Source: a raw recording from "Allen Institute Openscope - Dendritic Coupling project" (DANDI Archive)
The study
Awake head-fixed mice, free to run on a wheel, watch familiar visual patterns that are violated in later sessions. The authors ask whether coupling between apical dendrites and cell bodies of pyramidal neurons depends on how well visual input matches predictions.

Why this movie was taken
It is one of many recordings in the collection, not chosen for what it shows, and may be uneventful. Female mouse 647715 (Rbp4-Cre;Camk2a-tTA;Ai93, 155 days old), primary visual cortex, GCaMP6f in layer 5 pyramidal neurons (greyscale, brighter when calcium rises). Two planes were imaged simultaneously by two-photon at 9.5 Hz: left, nominal depth 6 µm, aimed at apical dendrites; right, 332 µm, aimed at cell bodies. A bright cell can ghost at the same spot in the other panel. Stimuli: 'worms' forward then reversed 0.7-9.7 s; 'flower' forward 10.7-19.8 s; 'Touch of Evil' reversed 20.8-29.8 s; 'Touch of Evil' reversed then forward 30.8-39.8 s; 'flower' reversed 40.8-49.8 s; blank screen between. Running speed 28-37 cm/s throughout (2.5 s means). Clip 0-50.12 s, 160 frames, each averaging 3 raw frames (about 0.32 s); motion-corrected and denoised by the authors. Contrast is fixed but separate per panel (gamma 0.7), so brightness cannot be compared between panels. Scale not recorded; orientation may be rotated or mirrored.

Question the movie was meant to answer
How does calcium activity in each plane vary over time during forward and reversed natural movies, and is activity in the two planes related?

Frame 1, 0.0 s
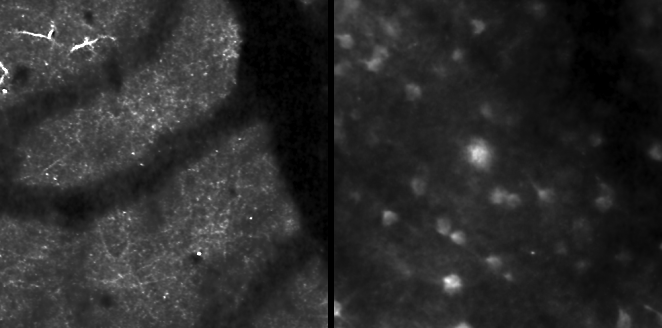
Layer 5 pyramidal neurons fill both planes, sampled at opposite ends of the same cell class. Their cell bodies lie in the deeper plane as scattered round somata, some ring-like because GCaMP6f is largely kept out of the nucleus. Their apical dendrites climb to the pial surface and branch into tufts, which form the dense mesh of fine processes and puncta in the superficial plane. Unlabelled surface vessels cut dark channels through that mesh, and the widest probably absorbs light and dims the somata beneath it.

In other work, basal dendrites receive much of the feedforward visual drive while tufts collect feedback from higher areas. Back-propagating spikes and dendritic calcium spikes can link the compartments. The experiment asks whether that link depends on how well the visual input is predicted; forward and reversed movies will now drive both planes.

The screen is still blank and the mouse is running fast, a state that often raises visual cortical gain. One soma is far brighter than its neighbours, and a few tuft branches outshine the surrounding mesh. One frame cannot separate raised calcium from strong expression, and nothing yet shows that these branches belong to any soma in view.

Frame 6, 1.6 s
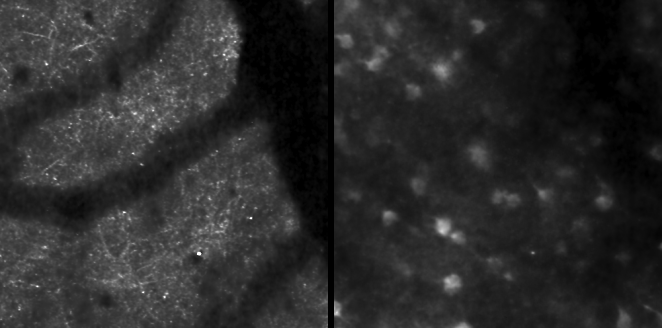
The strong activity at the start is subsiding, and different neurons are becoming active as the movie begins. The brightest soma stays high until 0.3 s, then fades over about a second, much as GCaMP6f signal falls once spiking slows and the cell clears calcium. That answers the earlier question: much of its brightness was calcium, not just strong expression. The bright tuft branches also dim, mostly by 0.6 s. Their joint decline suggests they share one tuft-wide event, perhaps a dendritic calcium spike or back-propagated firing. Both declines begin before the stimulus at 0.7 s, so the movie did not cause them.

By 1.3 s a previously faint soma brightens, and by 1.6 s one member of a neighbouring pair follows. These are probably spike bursts, and their timing fits a response to the movie, though spontaneous or running-related firing is possible. No comparable tuft event accompanies them in view, but their tufts may lie elsewhere.

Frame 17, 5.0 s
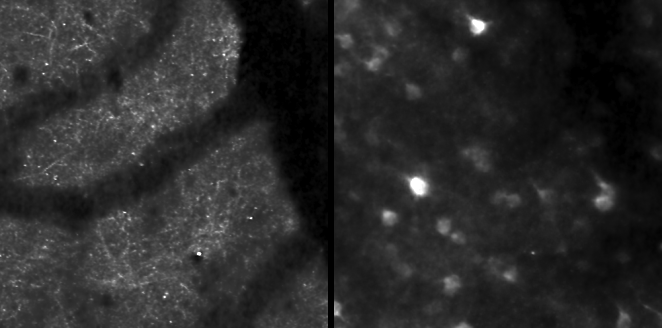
Layer 5 neurons are firing sparsely and in turn as the movie plays, and tuft and somatic activity peak at different moments. Around 2.2 s a few somata brighten modestly, then fade. At 2.8 s two groups of tuft branches, on either side of a surface vessel, flare together and are largely dim again by 3.2 s. Such a brief, multi-branch rise suggests a dendritic calcium spike or back-propagated burst, in one neuron or several. A soma at the field's edge is also bright from 2.2 to about 3.2 s, but timing alone does not show that those branches are its own.

After a lull, two somata surge between 4.4 and 5.0 s. One had been a dim ring and now looks filled, probably because a strong burst saturates the display. A third brightens less, together with its adjoining process. The tuft mesh shows no comparable surge; their tufts may lie outside this thin plane, or the spikes may not have invaded them strongly.

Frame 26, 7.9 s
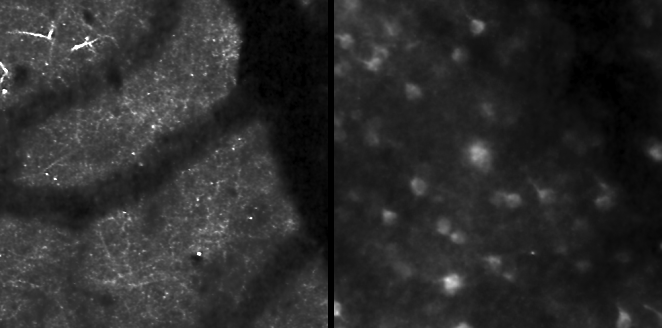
Layer 5 somata keep firing in relay, then a few tuft branches fire abruptly together. The two somata that surged earlier fade over one to two seconds; one regains its ring shape, supporting the idea that it had saturated. Meanwhile a neighbour peaks around 5.7-6.0 s, a corner soma at 6.3 s, and one of two touching somata at 6.9 s. If the two movie halves are equal, reversal came near 5.2 s. About nine of some forty somata are raised together by 6.0-6.3 s, the most so far, but they switch on one after another from 4.7 s, some before the presumed switch. That fits cells tuned to different content better than one shared surprise response.

After a lull at 7.6 s, several separate tuft branches brighten strongly by 7.9 s while the surrounding mesh barely changes. They are the same branches that were bright as the recording opened, so one set of dendrites, probably one tuft, has fired again by a dendritic calcium spike or a strongly back-propagated burst. The broad, hazy soma that rises with them, probably just out of focus, is also the cell that was brightest at the start. A second, sharper soma brightens too. The repeated match makes the hazy cell a good candidate parent, though two coincidences cannot prove it.

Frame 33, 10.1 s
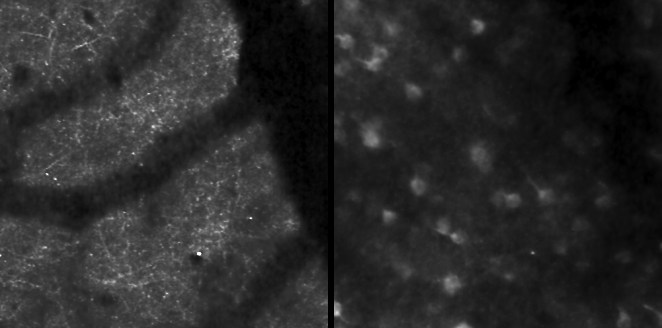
The tuft event runs its course and fades, then one soma fires as the screen goes blank. The bright branches peak at 8.2 s and dim to thin, faint processes by about 9.5 s, as expected when a brief calcium influx ends, the dendrites clear calcium and GCaMP6f unbinds it. A separate tuft cluster flares at 8.5-8.8 s and is gone by 9.5 s. It stayed dark while the first branches fired, both now and as the recording opened, so it probably belongs to another neuron.

The hazy soma peaks at 8.2 s with the first branches and then declines more slowly than they do, while the other bright soma is already fading. A soma at the field's edge was also active at 7.9-8.2 s, but it fired more strongly at 2.5-2.8 s without these branches. The hazy soma therefore remains the better candidate parent. Only a faint soma rises with the second cluster, and it had risen more at 6.3 s with that cluster dark.

Between 9.8 and 10.1 s, just after the movie ends, a previously faint soma jumps sharply without an obvious tuft partner. An offset response is possible, but so is spontaneous firing.

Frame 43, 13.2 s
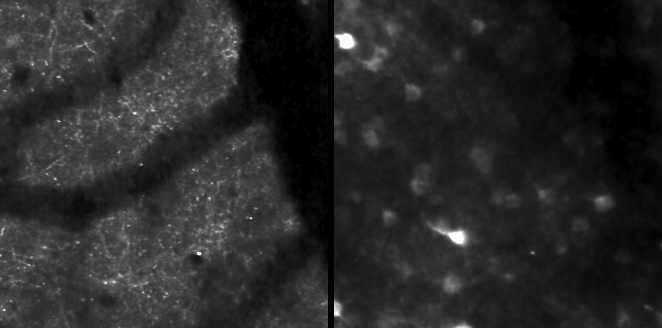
Layer 5 neurons stay quiet as the flower movie starts at 10.7 s, then a few fire strongly one after another. The soma that fired as the screen went blank fades by about 11.7 s, and no population burst marks the new onset. A corner soma is bright by 12.3 s and dimmer by 13.2 s. One member of the close pair starts to rise by 12.6 s and looks saturated by 13.2 s, when a soma near the field's edge has also surged. This delay and staggering suggest responses to particular movie content rather than to onset itself, though one presentation cannot exclude spontaneous firing.

The process passing its quieter partner brightens along with the active soma, so it is probably that cell's dendrite, filled by back-propagating spikes. The tuft mesh barely changes, apart from a short branch at its edge that brightens by 12.6-13.2 s. Strong somatic activity thus has no clear tuft counterpart here, although the cells' own tufts may lie outside the imaged plane.

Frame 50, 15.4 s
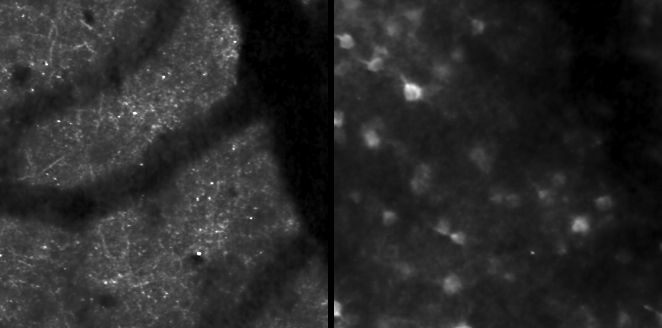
Layer 5 neurons continue their relay through the flower movie: one set of cells recovers as others fire in turn, without a shared tuft event. The saturated member of the close pair dims steadily from 13.6 s and is near its partner's level by about 15 s. The process crossing the partner fades with it while the partner stays steady, which strengthens the view that this dendrite belongs to the active cell. The edge soma stays saturated until 14.2 s, then declines.

Meanwhile, a soma across the field peaks at 13.6-13.9 s, another peaks at 14.2 s, and a hazy profile overlapping the ring-like soma that saturated at 5.0 s rises at 14.5-14.8 s, probably a second cell lying over or under it. An edge soma follows at 14.8-15.1 s. By 15.4 s, a dim soma and its attached process brighten abruptly as another soma rises farther away. Rises are faster than decays, as expected for spike bursts followed by calcium clearance and slow GCaMP6f unbinding.

In the tufts, two short branches flare separately, one at 13.6 s and one around 14.5 s, each dimming within about half a second. Both overlap several active somata, so their parents cannot be identified. This staggering probably reflects different stimulus preferences, though the movie is shown forward only once here.

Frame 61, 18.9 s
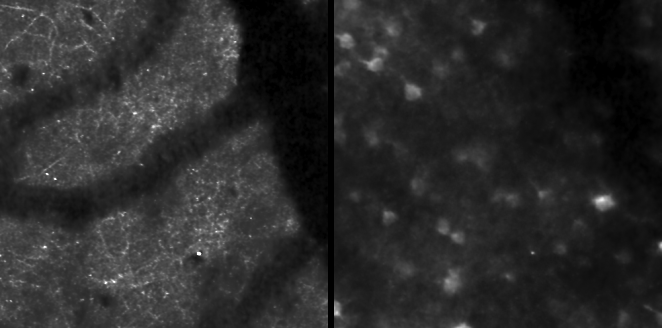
Layer 5 neurons continue to fire one after another, and near the end of this interval a set of tuft branches becomes active. The soma that rose at 15.4 s peaks by 16.1 s, and a hazy, probably out-of-focus neighbour flashes with it but is nearly dim by 16.7 s, perhaps after fewer spikes. By 16.7 s the next soma surges to saturation together with its attached process, consistent with back-propagating spikes filling a proximal dendrite, then fades over about 1.5 s. A fainter cell peaks briefly near 17.0 s.

No broad tuft event matches these bursts. Instead, long branches on one side of a surface vessel brighten faintly from 17.7-18.3 s and stand out by 18.9 s, probably as calcium builds up along one or a few tufts. A soma across the field and another at its edge surge by 18.9 s, but they still looked quiet at 18.3 s, when the tuft was already brightening. They overlap with its later phase, which is weak evidence that they are its parents.

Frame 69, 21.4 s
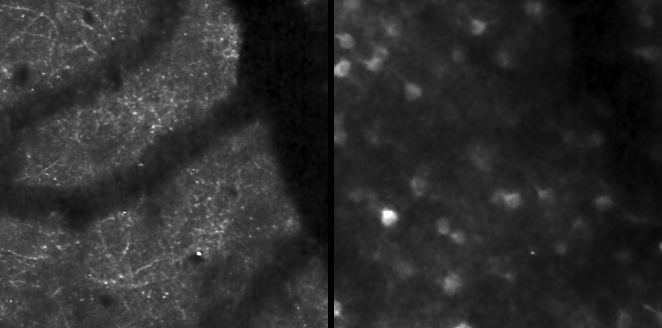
Some tuft branches that had brightened slowly now flare abruptly, and somata surge with them as the flower movie ends. By 19.2 s, several long branches on one side of the surface vessel outshine the almost unchanged mesh, then fade to near their earlier level by 20.5 s. This two-step rise could reflect weak dendritic input or sparse spiking followed by a dendritic calcium spike or back-propagated burst.

A soma that was faint at 18.9 s jumps by 19.2 s, peaks with the branches at 19.5 s and then fades. The soma cut by the field's border, already rising at 18.9 s and highest at 19.2-19.5 s, follows the flare just as closely. Another near the edge peaks at 19.5 s, and the cell across the field fades more slowly than the branches. With several good matches to one event, parentage stays open. The flare precedes the 19.8 s offset, so blanking did not trigger it.

Both planes become quiet through the blank. By 21.4 s, about 0.6 s into the reversed Touch of Evil, one soma surges to saturation while an edge soma and one lobe of a two-lobed profile brighten less. No tuft flare accompanies this possible stimulus response.

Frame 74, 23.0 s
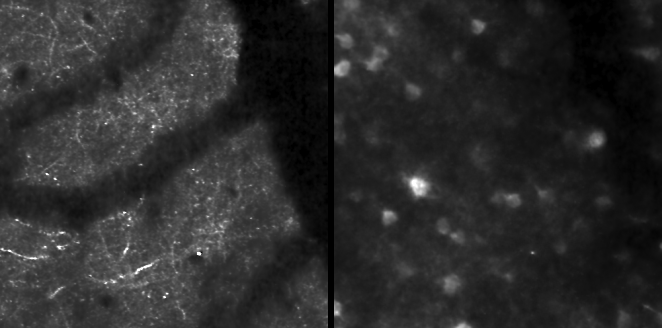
The tufts produce one of their strongest events so far while the earlier burst of somatic firing is dying away. Three somata, including the one saturated at 21.4 s, are bright together at 21.8 s and decay through 22.7 s. Only one lobe of the two-lobed profile flares strongly, which supports two overlapping cells.

Tuft puncta are slightly raised by 22.1 s. Several separate branches then rise steeply by 22.4 s and peak near 22.7 s, while the surrounding mesh barely changes. By 23.0 s one long branch has lost about two thirds of its signal, whereas the others keep some two thirds to four fifths. Branches of a single tuft usually move together in layer 5 cells of mouse visual cortex [PMC6974354], so this split suggests that at least two neurons took part, each with a regenerative calcium spike or strongly back-propagated firing.

By 23.0 s, a ring-like soma surges along with its short proximal dendrites, and another soma across the field brightens. The second had begun to rise by 22.7 s and the ring-like one barely had, so the tuft event leads both main bursts. A dendritic spike could have promoted such firing, but the active tufts may instead belong to cells outside the field.

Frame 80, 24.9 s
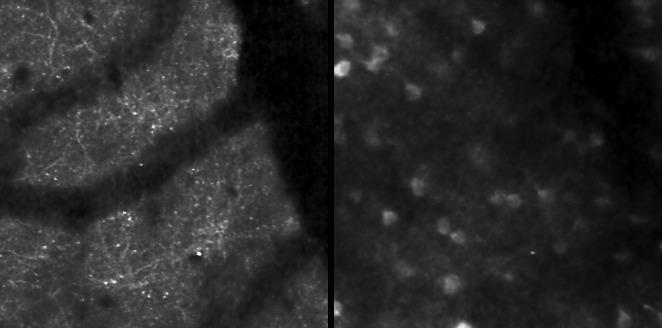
The tuft event ends quickly and its associated somatic bursts fade more slowly, while other layer 5 neurons take over without recruiting the imaged tufts. The bright branches are much dimmer by 23.3 s and near background by about 24.0 s. The ring-like soma stays high through 23.3 s, then declines until its ring is faint again at 24.6-24.9 s; its short proximal dendrites fade sooner. Thin dendrites probably clear calcium faster than the bulky soma because they have more membrane per volume. Longer somatic firing could also explain the lag, so parentage remains open.

As these cells recover, an edge soma surges to saturation at 23.6-24.0 s and decays only partly by 24.9 s. A corner soma rises at 23.6 s, peaks at 24.0 s and fades, while a third, cut off by the field's border, brightens at 24.0-24.3 s and remains high. The tufts show no comparable flare, so strong somatic firing again lacks a visible partner, although tufts of these border cells may well lie outside the field.

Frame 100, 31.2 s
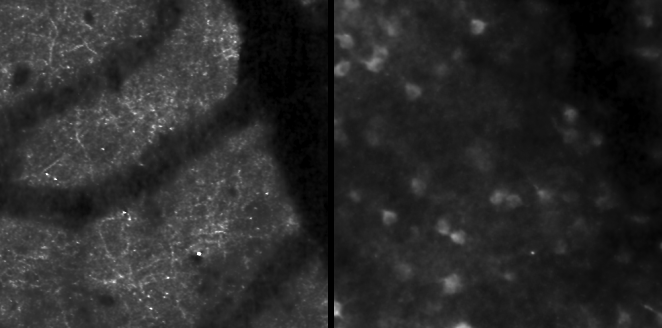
Two long tuft branches on opposite sides of a surface vessel fire in three successive bouts, and one soma steps up with each of them. The branches rise from 25.8 s and peak at 26.2 s, at 27.4 s and again at 28.4 s, dimming between bouts and fading by about 29.6 s. One lobe of the two-lobed profile rises at 26.2 s, again by 27.4-27.7 s and again by 28.4-28.7 s, while the other lobe stays dark. Its calcium climbs higher with each bout because the soma has not recovered before the next, whereas the branches largely reset. Repeated spike bursts that invade the tuft, or dendritic calcium spikes that drive the soma, would give this pattern. Three matched bouts make a shared neuron likely, though the dendrite linking them is not traced.

A previously faint, hazy soma is a poorer match: it is already bright at 25.5 s, before the branches, peaks at 25.8 s, then only declines through all three bouts.

By 28.1 s, one of the close pair has saturated again with its process, and a few other somata are bright; only a short tuft branch flares then. Most fade around the blank, then one soma brightens by 30.9-31.2 s, within about 0.4 s of the next movie, possibly an onset response.

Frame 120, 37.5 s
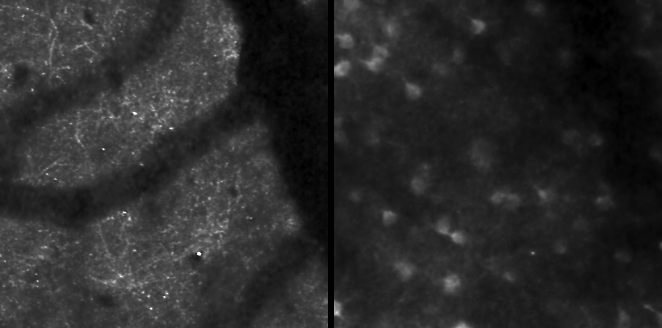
Layer 5 neurons keep taking turns firing through the reversed half of the movie, and one strong tuft event punctuates the relay. At 32.5-32.8 s a horizontal branch and a long one running away from it flare together, then fade by about 33.4 s. The long branch also fired at 22.4-22.7 s, when the horizontal one stayed dark, and the other branches of that event stay largely dim now. This supports more than one neuron in the earlier flare. A soma with an attached process rises as the branches peak at 32.8 s and is highest at 33.1 s. The dendrites lead by about a frame, which a dendritic calcium spike could explain, but one event cannot show a shared cell. The soma that brightened just after onset is a near neighbour of this one and stays dim, so its single burst could still be an onset response.

One lobe of the two-lobed profile then surges to saturation at 33.7-34.0 s and is nearly dim by 35.3 s. Its partner's two branches do not join in. An edge soma saturates by 34.0 s, then decays until its ring shows again.

At 35.3 s, near the presumed switch to forward play, only the hazy cell overlapping a ring-like soma brightens modestly, and both planes are then nearly quiet through 37.5 s. No population burst marks the switch.

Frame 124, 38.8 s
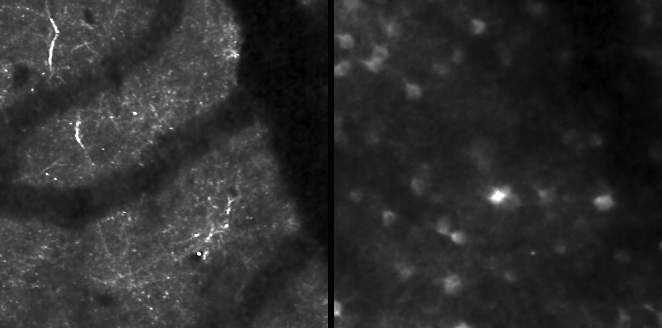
Tufts and somata in both planes become strongly active within the same 0.3 s, one of the closest matches so far. Apart from one faint soma that rises briefly at 37.8-38.1 s, the neurons are quiet until 38.1 s. By 38.5 s, two branches in neighbouring patches separated by a surface vessel flare, and two somata surge: one lobe of the two-lobed profile and a cell farther along. These are the same branches and the same lobe that fired together three times between 26 and 29 s, when the other cell was silent. That makes the lobe by far the likelier parent. The second lobe barely changes, further evidence that these are two neurons.

A separate branch cluster rises only slightly at 38.5 s and stands out by 38.8 s. It also fired at 2.8 s without these two branches and stayed dark in the bouts at 26-29 s, so it probably belongs to a different neuron. The branches across the vessel that joined it at 2.8 s stay quiet now, so that earlier event probably also involved more than one cell.

The bright branches do not overlie the bright somata, so ghosting cannot explain them. Forward-movie content could have driven this coactivity; one presentation cannot show it.

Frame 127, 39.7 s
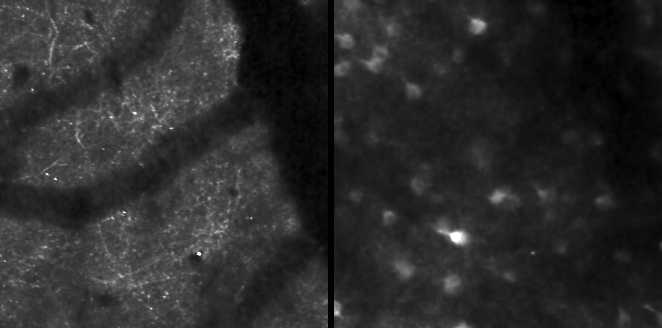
The joint event ends quickly in both planes, and a different layer 5 neuron then bursts without a tuft partner in view. All three active groups of tuft branches are much dimmer by 39.1 s and near background by 39.4 s. The cluster that stood out last fades with the others although it probably belongs to another cell, so similar decay alone does not identify one tuft. The active lobe of the two-lobed profile and its distant companion decline over the same period, with the lobe still raised at 39.7 s, again slower than the branches it repeatedly fires with. Thin dendrites clear calcium faster than a bulky soma, which would give this lag within one neuron.

By 39.4 s one of the close pair surges, saturating by 39.7 s, and the process beside its steady partner brightens with it, again consistent with back-propagating spikes. This cell has burst during several different movies, so it is not selective for just one. The burst starts before the 39.8 s offset, so blanking did not trigger it. A soma across the field also brightens modestly.

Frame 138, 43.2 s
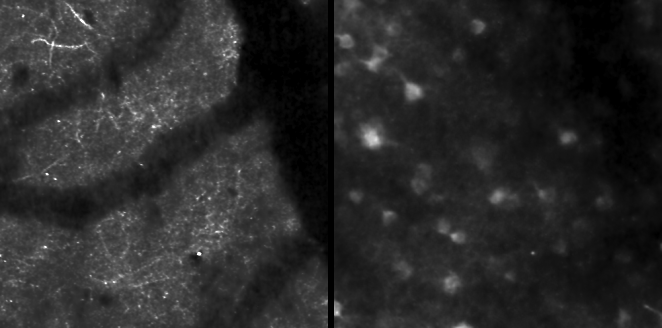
Several layer 5 neurons fire together soon after the reversed flower movie begins, and three tuft events in different dendrites follow within about 1.6 s. The saturated member of the close pair fades through the blank, while a hazy soma peaks at 40.0 s and is dim by 41.0 s.

By 41.6 s, about 0.8 s into the movie, a corner soma, one at the border and a few others are up together. This is more synchronous than at earlier onsets and could be a delayed onset or early-content response. A short tuft branch flares then. At 42.2 s separate branches on both sides of a surface vessel flare strongly and fade by about 42.9 s. A small soma that peaked at 41.9 s leads them by one frame, as spikes invading a tuft would, but a single event is weak evidence. One lobe of the two-lobed profile rises moderately at 41.9 s while its usual branches barely change, so a weaker burst may not have reached them.

Between 42.6 and 43.2 s, two long tuft branches ignite while the branch that one of them crosses does not, so the influx is confined to particular dendrites, probably by a dendritic calcium spike or back-propagating burst. A broad soma with a thin process surges over the same period, as do two others; three candidates leave parentage open.

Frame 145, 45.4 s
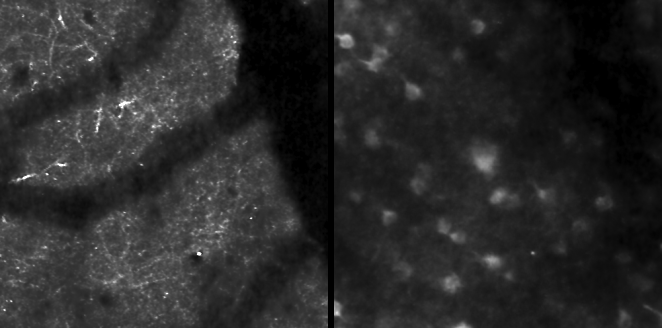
Two tuft events follow one another through different dendrites, each with somatic firing. By 43.5 s the two branches that ignited first are fading, while the previously silent crossing branch flares together with a short branch beyond the surface vessel. Crossing dendrites that fire about 0.3 s apart probably belong to different neurons, although delayed spread within one tuft is possible. The lobe of the two-lobed profile that fired with these two branches at 26-29 s and 38.5 s rises alongside and saturates at 43.8 s, whereas the broad soma is already declining. This is the fifth matched bout, with different bystander cells each time, so the lobe and the two branches very probably belong to one neuron.

The tufts are nearly quiet by 44.8 s. At 45.1 s an elongated soma surges; by 45.4 s several separate branches flare abruptly as a large, hazy soma, already rising slightly, brightens strongly. It lies beside and partly over the hazy soma of the opening and 8.2 s events but is centred differently, and the branches differ too, so it is a second neuron. It follows the branches more closely than the elongated cell. Back-propagated firing or a dendritic calcium spike could link them. Presumed reversed-movie content may drive both bursts, but neither coincides with stimulus onset.

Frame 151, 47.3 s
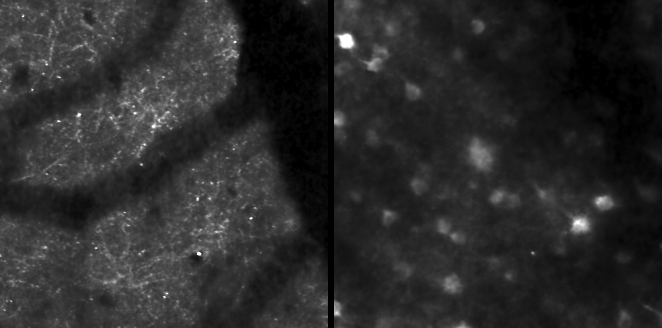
The tuft event ends within about half a second, and layer 5 somata go on firing in turn without a comparable flare. The bright branches hold through 45.7 s and collapse by 46.0 s, whereas the hazy soma fades more slowly until about 47.0 s. Faster clearance in thin dendrites or longer somatic firing could explain that lag if they share a cell. The elongated soma, which led the event, is almost dim by 46.0 s.

A corner soma then climbs to saturation by 46.3 s, a ring-like soma surges by 46.7 s, and its neighbour rises at 47.0 s and bursts by 47.3 s, with fine dendrites now visible around it, probably filled by back-propagating spikes. The tufts add only modest punctate brightening.

A hazy soma rises again in the same place at 47.3 s, but it is the other of the two overlapping cells, the one bright as the recording opened and at 8.2 s. The branches of the 45.4 s event therefore need not reignite, and their silence says nothing against that pairing. The branches that fired with this cell before also stay dark. Its calcium reaches less than half its 8.2 s level, so a weaker burst probably failed to engage the tuft.

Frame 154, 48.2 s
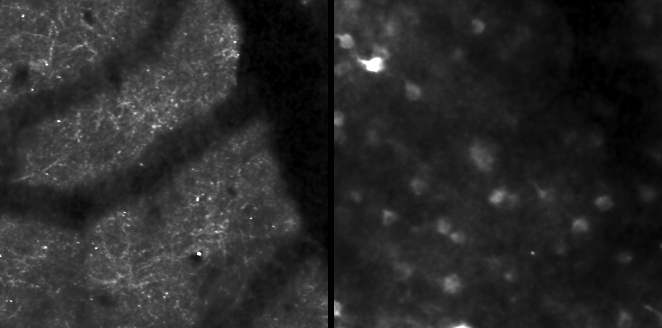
Layer 5 firing passes to new cells, while the tufts produce only small, brief branch events. The corner soma and the neighbouring pair that burst together decay through 48.2 s, as expected once spiking slows and calcium is cleared. The hazy soma peaks at 47.6 s and then falls without its earlier branches firing, so spiking in this cell does not always engage them.

At 47.6 s a short branch that flared at 41.6 s lights again as an edge soma peaks. That soma was silent at 41.6 s, so the coincidence does not identify a parent. At 47.9 s one lobe of the two-lobed profile peaks as its usual long tuft branch brightens, and both dim by 48.2 s. The soma reaches about half its strongest level but the branch only about a quarter. This graded loss fits back-propagating spikes that weaken toward the tuft; in other work, small somatic events in visual cortex layer 5 are the ones most often lost there [PMC6974354].

Between 47.9 and 48.2 s a soma jumps to saturation with its attached process, while the ring-like cell touching it stays steady. This is probably a strong spike burst filling the proximal dendrite by back-propagation. No comparable tuft flare accompanies it, though its tuft may lie outside the plane.

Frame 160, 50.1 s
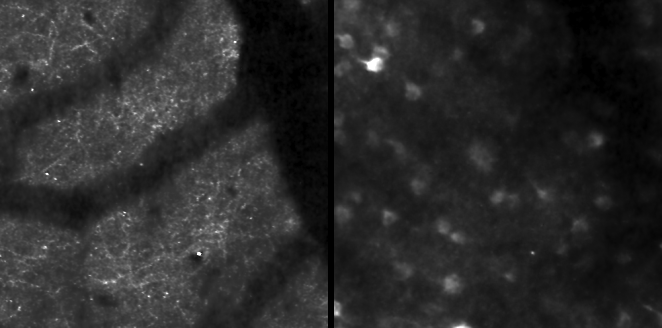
One layer 5 neuron keeps firing strongly through the last seconds of the reversed flower movie while the imaged tufts stay nearly quiet. Its soma and attached process remain saturated from 48.2 to 49.8 s and shrink only slightly by 50.1 s. A single burst would have begun to decay visibly, so repeated spiking probably keeps calcium high, although saturation hides the detail. The ring-like cell touching it brightens from 49.2 s, peaks around 49.5 s and then dims. Spillover from its neighbour is unlikely to explain all of this, because the ring barely changed during that cell's initial surge.

An elongated soma brightens briefly at 49.8 s. By 50.1 s, just after the screen blanks, a distant soma jumps, which could be an offset response or spontaneous firing.

In the tufts, a small hazy patch brightens directly over the saturated cell and is a ghost of it rather than dendritic activity; otherwise only isolated puncta change. Across the recording, many somatic bursts have no visible tuft partner, yet one lobe of the two-lobed profile and two branches across a vessel rose together in five strong bouts and one weak one. That points to real soma-tuft coupling in at least one neuron, with weaker bursts reaching the tuft poorly. It does not link coupling to prediction.

